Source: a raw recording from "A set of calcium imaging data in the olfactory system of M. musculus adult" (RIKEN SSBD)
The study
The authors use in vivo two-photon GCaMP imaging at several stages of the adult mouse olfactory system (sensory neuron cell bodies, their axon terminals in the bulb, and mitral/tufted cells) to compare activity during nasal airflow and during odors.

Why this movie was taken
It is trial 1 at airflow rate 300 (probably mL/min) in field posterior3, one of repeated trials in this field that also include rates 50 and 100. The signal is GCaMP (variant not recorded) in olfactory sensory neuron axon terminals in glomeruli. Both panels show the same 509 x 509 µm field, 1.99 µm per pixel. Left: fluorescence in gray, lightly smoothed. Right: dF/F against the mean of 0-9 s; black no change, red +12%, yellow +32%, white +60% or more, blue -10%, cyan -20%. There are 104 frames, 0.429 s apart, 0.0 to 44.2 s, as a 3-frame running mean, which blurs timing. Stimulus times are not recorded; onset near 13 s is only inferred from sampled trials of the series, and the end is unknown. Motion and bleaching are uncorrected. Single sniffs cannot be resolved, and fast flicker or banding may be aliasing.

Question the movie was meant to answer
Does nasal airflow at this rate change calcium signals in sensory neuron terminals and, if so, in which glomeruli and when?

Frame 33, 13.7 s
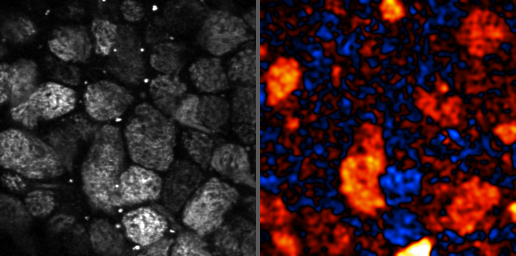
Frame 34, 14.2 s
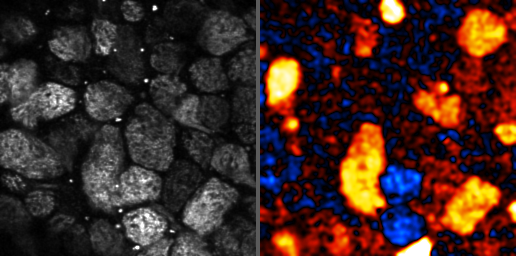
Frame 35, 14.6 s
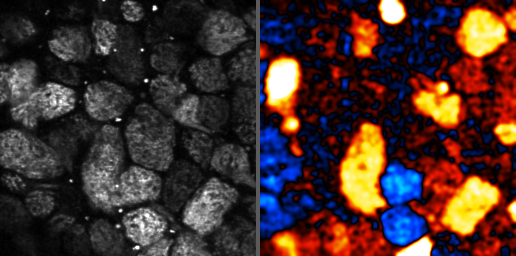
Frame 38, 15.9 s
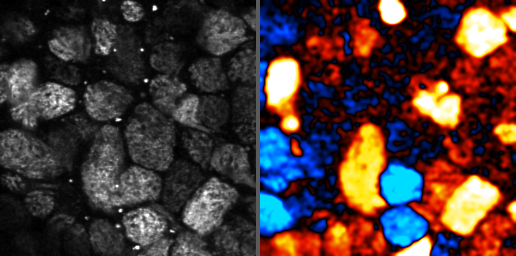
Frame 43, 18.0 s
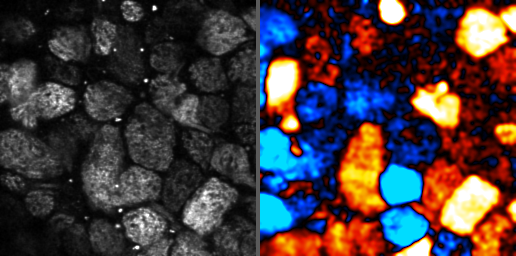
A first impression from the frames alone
Large bounded calcium losses recruit over about ten seconds through a cluster of mostly neighbouring glomeruli. Seen: the bright pair dips at 13.7-14.2 s, the left-edge and upper-left glomeruli from about 14.6-15 s, the mid-upper pair from about 16.3 s and the large central one clearly by 18-23 s. Most lie in a band from the left edge to the centre, while the strongest gains lie largely around it. Several losses reach 20% or more with sharp borders against rising neighbours. Inference: airflow may remove tonic receptor input, or inhibition may spread between glomeruli. The staggered, neighbour-to-neighbour timing is not explained by simple removal of one shared input. Delayed blood-volume absorption or a pH effect on GCaMP could also give slow losses, although sharp glomerular borders make vessels less likely.

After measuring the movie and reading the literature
Airflow dims some glomeruli; no spread found
Blowing air through a mouse's nose repeatedly lowered the calcium signal in about a third of the smell-nerve glomeruli measured, some seconds later than others, but we found no sign that the loss spreads from one glomerulus to its neighbours, and the cause was not tested.

The cause of these losses is untested: no blocker, cell-body recording or inert label exists in this dataset. What the pixels show is narrower. In one imaged field, airflow at rate 300 lowers the signal below -10% in 13 of 40 measured regions, by 30-50% in the strongest of the first reader's glomeruli, beside neighbours that rise. Losses appear in all five other movies opened. Sub-pixel drift and a rising field mean at 300 speak against lateral motion and bleaching; axial movement at the left edge is not excluded. The 3-frame mean blurs sub-second differences but cannot make lags of several seconds.

The stagger is also real. The bright pair reaches half its fall near 15 s, the mid-upper pair at 20 s or later, and the order repeats in all pairs of the four trials. I found no ordering by distance: not from the first bright loser in 4 of 4 trials, not from any of three candidate sources, and not from the nearest of several prompt losers. Artificial waves in the same layout were recovered. The sample is small, and one result leans the other way: the lower half of the central glomerulus, nearer the bright pair, tends to fall earlier. Losses are weakly clustered at 300 and not measurably at lower flow.

I first read the order as changing with flow. Proper timing corrects this: the order at 100 matches that at 300 (0.89), and at 50 the match is weak (0.43). What changes clearly is one glomerulus, the right mid-upper one, about 4-5 s earlier and deeper at both lower rates.

For that glomerulus, a slow loss mixed with faster airflow excitation predicts held-out trials better than a delayed loss in 4 of 4, and the same holds for the short top and upper-left ones. It holds in 3 of 4 trials for the central, 2 of 4 for the bottom-right and 1 of 4 for the left mid-upper glomerulus, so true delays remain possible there. Several prompt losers instead carry extra loss that follows the excitation, and some deepen with flow; lateral but non-spreading inhibition is therefore a live rival. Against it as a full account, the first bright glomerulus falls nearly as much at 50, where few glomeruli are excited.

Inference: airflow removes or suppresses tonic receptor activity in particular inputs. Inhibitory responses in mouse sensory terminals are already reported for odours (PMC7335155). The probable source paper was not readable and may already show these losses. What may be new is flow dependence in single glomeruli, resting on one clear case and one trial per lower rate.

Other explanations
(1) Inhibition spreading between neighbours: about 10%. For: weak clustering at 300, central's lower half earlier, adjoining late group (central and the mid-upper pair). Against: all distance tests above.
(2) Non-spreading presynaptic inhibition coupled to excited glomeruli (GABA-B, D2): about 25%. For: pair B (-16, -16, -31% at 50, 100, 300), left edge (-14, -20, -33%) and upper-left (-21, -25, -47%) deepen with flow; the mixture fit gives NEGATIVE gain weights to the striped glomerulus (-0.34), pair B (-0.10) and left edge (-0.07), meaning extra loss that follows the excitation. Against: at 50 the summed gains are 2.5 versus 14.7 at 300, yet pair A falls -36 versus -41% and mid-upper right falls more; no relation to distance from the nearest gainer. Diffuse or saturating inhibition remains open.
(3) Truly delayed suppression, per glomerulus, without spread: open for mid-upper left, central and bottom-right.
(4) Blood absorption: about 2%; against it, losses of 30-50% bordered sharply by gains.
(5) Axial motion: about 3%, untested; more plausible at the left edge. Bleaching: against, because signals recover.
(6) pH effect on GCaMP: about 3%, untested.
Ambient-odour removal and direct flow-dependent receptor inhibition cannot be separated within the favoured explanation.

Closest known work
NEAREST OPENED: PMC7335155 (passages). Same: inhibitory responses in mouse OSN terminals, more easily detected in glomeruli than in cell bodies. Different: odours and mixtures; no airflow-rate series or loss timing in the passages read. Left as new, if the source does not have it: airflow-evoked losses, their repeatable stagger, and one glomerulus whose timing changes strongly with flow.
PMC13116878 (opened): stable glomerulus-specific basal activity, partly endogenous and airflow-driven OSN firing. Same: a tonic signal that could be lost. Different: awake mice, indicator also in bulb neurons, no airflow-evoked loss in terminals in passages read.
PMC7378796 (opened, passages): sniff-locked OSN input; no sustained losses in passages read.
Inagaki et al. 2020, Cell Reports (not opened; reference): by title, widespread inhibition in mouse OSNs in vivo; possibly the nearest of all.
PMC5676773 (not opened; abstract): fly odours inhibit constitutive receptor activity.

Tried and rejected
Withdrawn: order does not persist across flow rates. Corrected rho is 0.89 (100) and 0.43 (50); without mid-upper right 0.95 and 0.55. Withdrawn: starts nearly together in all glomeruli; the late ones have later fitted starts. Withdrawn: no consistent gradient inside any glomerulus; central leans against this, while mid-upper right and left edge are mixed in sign and pair A differs by <=0.33 s. Narrowed: mixture explanation, to named glomeruli. No relation: loss versus resting brightness (rho -0.04), loss or timing versus distance to gainers. UL2 fits neither model. Searches did not return the source or Inagaki 2020; PMC7443284 could not be read.

